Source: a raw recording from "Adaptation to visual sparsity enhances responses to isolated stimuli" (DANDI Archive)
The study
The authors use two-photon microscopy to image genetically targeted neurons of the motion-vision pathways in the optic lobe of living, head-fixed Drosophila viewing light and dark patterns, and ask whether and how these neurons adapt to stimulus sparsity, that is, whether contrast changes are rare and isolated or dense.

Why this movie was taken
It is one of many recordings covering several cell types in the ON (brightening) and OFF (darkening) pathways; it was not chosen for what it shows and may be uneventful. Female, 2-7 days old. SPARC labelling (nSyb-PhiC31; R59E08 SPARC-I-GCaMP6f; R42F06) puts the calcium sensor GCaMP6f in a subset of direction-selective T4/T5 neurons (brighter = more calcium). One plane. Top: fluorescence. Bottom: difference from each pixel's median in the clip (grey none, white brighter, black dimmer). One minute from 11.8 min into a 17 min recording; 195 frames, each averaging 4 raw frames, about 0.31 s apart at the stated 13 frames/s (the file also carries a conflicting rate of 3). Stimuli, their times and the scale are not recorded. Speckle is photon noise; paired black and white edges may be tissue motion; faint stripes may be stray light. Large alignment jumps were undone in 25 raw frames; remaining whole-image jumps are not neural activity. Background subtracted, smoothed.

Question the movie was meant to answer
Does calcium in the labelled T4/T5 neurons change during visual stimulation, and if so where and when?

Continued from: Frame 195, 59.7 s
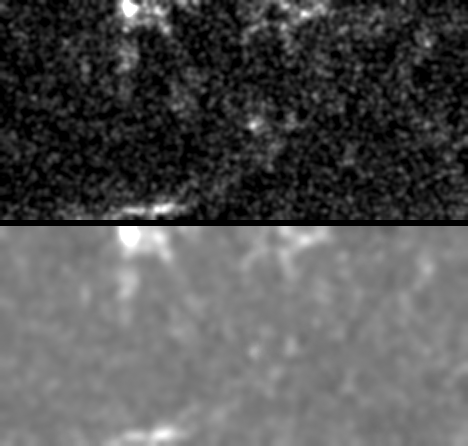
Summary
T4 and T5 neurons compute local motion direction. From other work, preferred-direction motion depolarises them, calcium enters through voltage-gated channels, and GCaMP6f brightens. Here sparse labelling isolates individual neurites, branches and swellings, but the tissue moved through the single plane for much of the minute.

From 0 to 42 s most processes were dim. A mid-field process and a lower-edge band faded, returned and changed outline repeatedly; a neurite with a diffuse end patch came and went, and upper-edge spots recurred from 25.5 s. The largest event came at 42.5–44.3 s: a body, a curved neurite with a swelling, an oblique process and an upper-edge cluster brightened one after another and faded. I read this as probably a calcium rise passing from cell to cell, with some movement mixed in. Afterwards, upper-edge cells, the band and paired mid-field spots recurred in changing combinations, alternating with the long mid-field neurite seen at 51.4 and 56.6 s. A large tissue jump at 57.2–57.5 s preceded the bright upper-edge body that lasted to the end.

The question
In part. Calcium probably changed in some labelled T4/T5 processes at 42.5–44.3 s. The body and the swelling rose at least tenfold above their low levels, stayed above half-maximum for 1.5 and 1.2 s, and faded nearly in place, at sites where faint structure was visible during the rest of the minute. Two other flies of this study with the same labelling give similar T4/T5 transients: about 6- to 16-fold, 0.9–3.4 s wide, and in at least one of them passing through bodies, neurites and arbors in sequence. Motion sweeping across neighbouring receptive fields would do this, but with no stimulus times, the event cannot be called visual. The usual mid-field site emptied at 42.2 s and the band moved, so a new depth may have added to it.

Most other changes look like movement. The mid-field process reached under fourfold, with a peak one frame wide, and changed outline as it flickered. Weaker candidates are the upper-edge body at 58.2–58.8 s, which brightened steadily, the paired spots with the arbor at 47.1–48.0 and 49.5 s, and the mid-field process at 36.6–37.2 s. The movie does not show whether the cells adapt to sparsity.

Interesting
First, the order at 42.5–44.0 s, from body to neurite to oblique process to upper-edge cluster, suggests a stimulus edge crossing the retinotopic map. Confidence is moderate that it is calcium and low that it is visual. The stimulus log, or repeats of the same stimulus, would test it.

Second, the upper-edge cells brightened in steps, about 1.6-fold from 25.5 s and 2.3-fold after 44 s compared with the first 25 s, while the mid-field process hardly changed. I favour drift in depth, with moderate confidence. A calcium-insensitive fluorophore in the same cells, with volumetric imaging, would separate depth from calcium.

Third, two sets of processes alternate: the mid-field neurite with its end patch, and the band with the upper-edge arbor. The brain may move between recurring positions, perhaps driven by the fly's muscles or haemolymph pumping. I am fairly confident of the recurrence, but the cause is a guess. Filming the proboscis and legs during imaging, or immobilising the head muscles, would test it.

Fourth, the neurite at 43.4–43.7 s runs dimly toward the band, and its swelling lies just below the paired spots, so band, swelling and spots may be one T4/T5 cell. Confidence is low. A high-resolution stack of the same fly, or single-cell labelling, could trace the connections.

